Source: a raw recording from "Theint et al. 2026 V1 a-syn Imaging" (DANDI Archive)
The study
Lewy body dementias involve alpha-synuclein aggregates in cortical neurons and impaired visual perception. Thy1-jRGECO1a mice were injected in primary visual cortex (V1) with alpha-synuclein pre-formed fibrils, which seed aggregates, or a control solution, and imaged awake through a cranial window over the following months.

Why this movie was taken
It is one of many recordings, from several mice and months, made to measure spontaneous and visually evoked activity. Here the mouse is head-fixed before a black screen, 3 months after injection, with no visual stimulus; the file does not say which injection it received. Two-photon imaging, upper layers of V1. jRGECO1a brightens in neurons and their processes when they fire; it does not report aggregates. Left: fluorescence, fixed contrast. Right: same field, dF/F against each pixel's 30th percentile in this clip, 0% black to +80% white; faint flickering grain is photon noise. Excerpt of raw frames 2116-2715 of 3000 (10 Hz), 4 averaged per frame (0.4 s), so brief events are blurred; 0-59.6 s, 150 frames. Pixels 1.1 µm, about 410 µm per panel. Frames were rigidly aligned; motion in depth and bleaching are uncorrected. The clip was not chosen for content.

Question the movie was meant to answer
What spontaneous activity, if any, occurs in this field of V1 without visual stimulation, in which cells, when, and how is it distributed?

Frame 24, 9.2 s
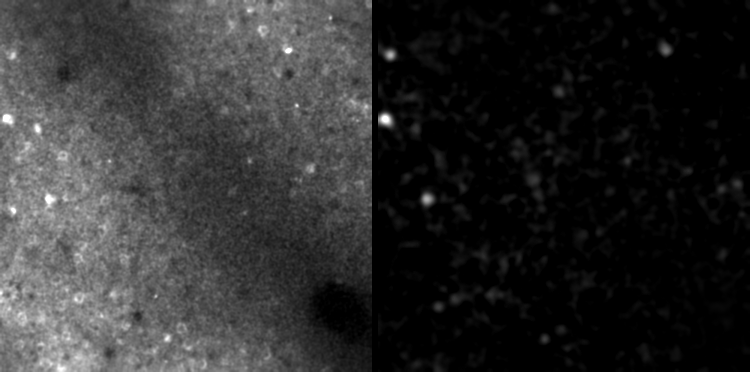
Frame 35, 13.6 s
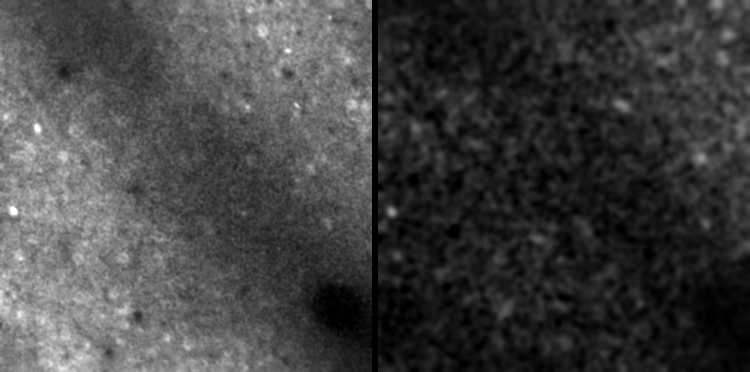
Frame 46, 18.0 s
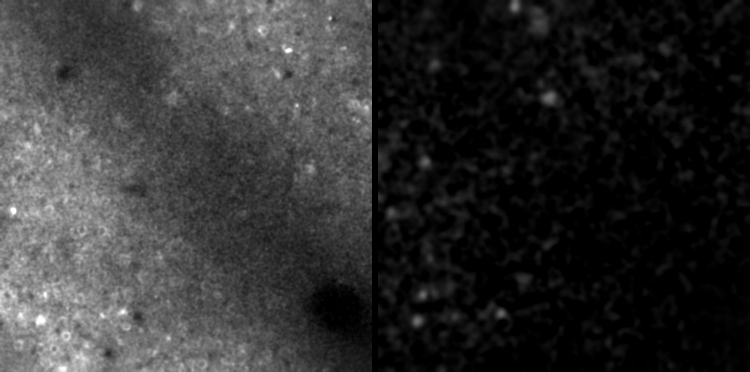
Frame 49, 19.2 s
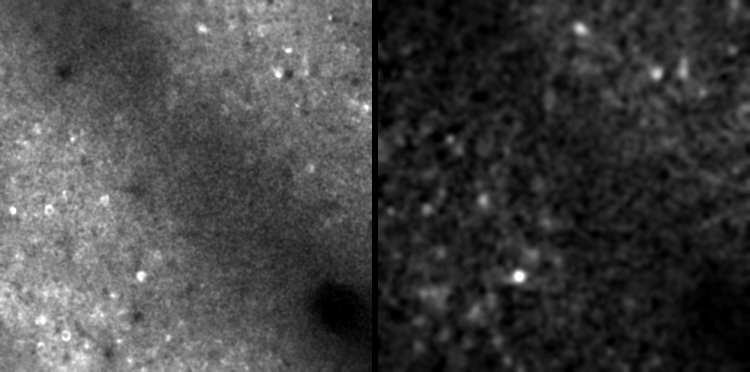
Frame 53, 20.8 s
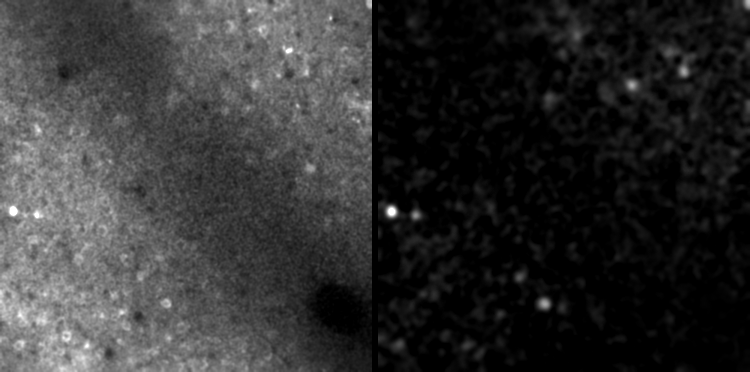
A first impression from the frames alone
The repeatedly active neurons form two sets that alternate with the two image planes. Seen by matching positions across the sheets: the upper left-edge neuron is clearly active around 8.8-12.8 s and again at 34.0-54.4 s, but not in the displayed frames between. The neuron left of the shadow is strong at 11.6 s and at 35.2-37.2 s. The lower soma beside the small vessel does the reverse: it is active at 2.4, 6.8 and 18.4-30.4 s and not seen in the displayed frames of 9.2-13.6 s or after 30.4 s. The notes report a similar plane at 8.8-13.2 s and late in the clip. Inference: part of the apparent turnover of active cells, and perhaps of the late decline, reflects which cells are in focus. A brain state that also changes posture and therefore depth could select both together, so plane position might even mark behavioural state.

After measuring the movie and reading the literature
Different neurons fire as the view shifts slightly
In one minute from one awake mouse, different neurons fire as the picture changes slightly and changes back, yet about 38 of 41 testable switching neurons keep their shape while silent, so neurons wholly leaving focus cannot explain most of the switching.

What cannot be settled comes first. Proving a change of focal depth needs a z-stack, an activity-independent label or the full recording, and none is available. The check that could be made, whether switching cells remain visible when silent, came out mostly against the focus account.

All three named cells switch as the first reader described. The upper-left cell and the cell left of the shadow have no events in frames 1-9 or 39-74 and many in 23-34 and after 77; the lower soma does the reverse. Both kinds fire in frames 10-22, so they are not strictly exclusive. Of 120 sites with enough events, 46 prefer the first kind of period, more than chance; 41 prefer the second, no more than chance. 'Two sets' is therefore only half supported by count. The preference itself recurs (rho .44; label-shift maximum .22).

The view also changes and comes back. In pixels away from active cells the difference map recurs (r .22, least active .15, dark .20), and shifting the labels in time does not reproduce it (p=.007, the smallest possible). Some dark profiles change (7 of 132 measures against 0 in the control), though horizontal displacement does not recur. A small tissue displacement fits best, but vessel dilation or out-of-focus activity could contribute, and the periods were picked from the same clip.

Does the view decide which cells are seen? Between quiet frames of the two states, 37-39 of 41 selective somata keep at least 85% of their own patch correlation; exchanging the soma for neighbouring tissue passes in 0-1 of 41. They have not left the field. The shadow cell is a crisp ring while silent. But the test cannot see a halving of brightness and only weakly detects blur, and quiet brightness is lower in the silent state in 42 of 43 sites, which residual calcium would also give. A graded focus effect therefore remains possible, most plausibly for the upper-left edge cell, which could not be tested. Most of the switching is most simply a real change in firing; that is an inference.

The late decline is not mainly a matter of view: the early similar-view block has 2.28 times the later event rate. The alternation was not found to repeat: three of five other movies step, and the only one with returns shows no return of its cell sets. Averaging could not create the blocks, but the 60 s excerpt gives only one and a half cycles.

The source paper was unreadable. The nearest opened paper, PMC7318612, already shows axial motion confounding V1 signals, and notes that somata are less affected. What is left is a single-clip case; a link to behaviour is untested.

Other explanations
1. Mainly focus-driven, cells leaving the plane (about 10%): against it, 37-39 of 41 shapes persist and the shadow cell stays crisp; for it, graded loss is not excluded and the upper-left cell fits. 2. Only neural activity, with no tissue movement (about 20%): out-of-focus neuropil activity and vessel dilation could produce the recurrent inactive-pixel map; against it, dark-profile position changes. 3. Rigid alignment, scaling or analysis artefact, including states picked from the same data (about 5%): shifts at most .12 px, gradients regressed out, label-shift null, but post hoc block choice remains. 4. Late decline due to plane: not supported as the main cause; B2, with the similar view, has 2.28 times (CI 1.64-3.06) the later event rate with the two named B cells excluded; bleaching and state remain open. 5. Plane marks behavioural state: untested, no pupil, running or posture data.

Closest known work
Nearest opened: PMC7318612 (Ryan 2020). Axial shifts of several micrometres in awake mouse V1 change ROI intensity and alter apparent running correlations. Same: awake V1, z-motion as confound, vessels as reference. Differs: synaptic boutons, and it says somata change relatively little with a few micrometres, which agrees with the census here. PMC8376248 (Perez-Ortega 2021, opened): missing ensemble members may be silent or displaced in z; across days, not within a minute. PMC5030095 (Pakan 2016, opened): locomotion and V1 firing in darkness; excitatory cells largely non-responsive. PMC9518861 (not opened; abstract): two-channel motion correction. Left as new: only one clip in which cell activity and a small tissue change recur together while most somata remain recognisable.

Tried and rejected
Display dF/F cell correlations (53% of 101 sites at |r|>.3) were confounded by the fall in whole-field brightness from about frame 76; replaced by soma/local surround. The first difference-map test shared state A (r .28); replaced by a disjoint one (.20). A 2.5 s-scale or shorter cause was not sought; 4-frame averaging cannot resolve it. Soma patch test was calibrated with synthetic controls: it detects absence, not moderate dimming, and the 6 px version even passes 80% contrast loss (41 of 41), because correlation ignores amplitude. Cell (160,196) is weaker in it (.65 across vs .82 within), so some somata do change. Site numbers differ with threshold and normalisation (216; 233). My earlier view that focus accounts for much of the turnover was narrowed by the census.
Processing: 4-frame averaging, resizing and smoothing cannot by themselves create opposite 10-36-frame states, but smoothing makes patch correlations high; rigid alignment leaves subpixel and local residuals; the 60 s excerpt allows only about one and a half cycles, and the 30th-percentile baseline affects only the right panel. Averaging could hide sub-0.4 s motion.

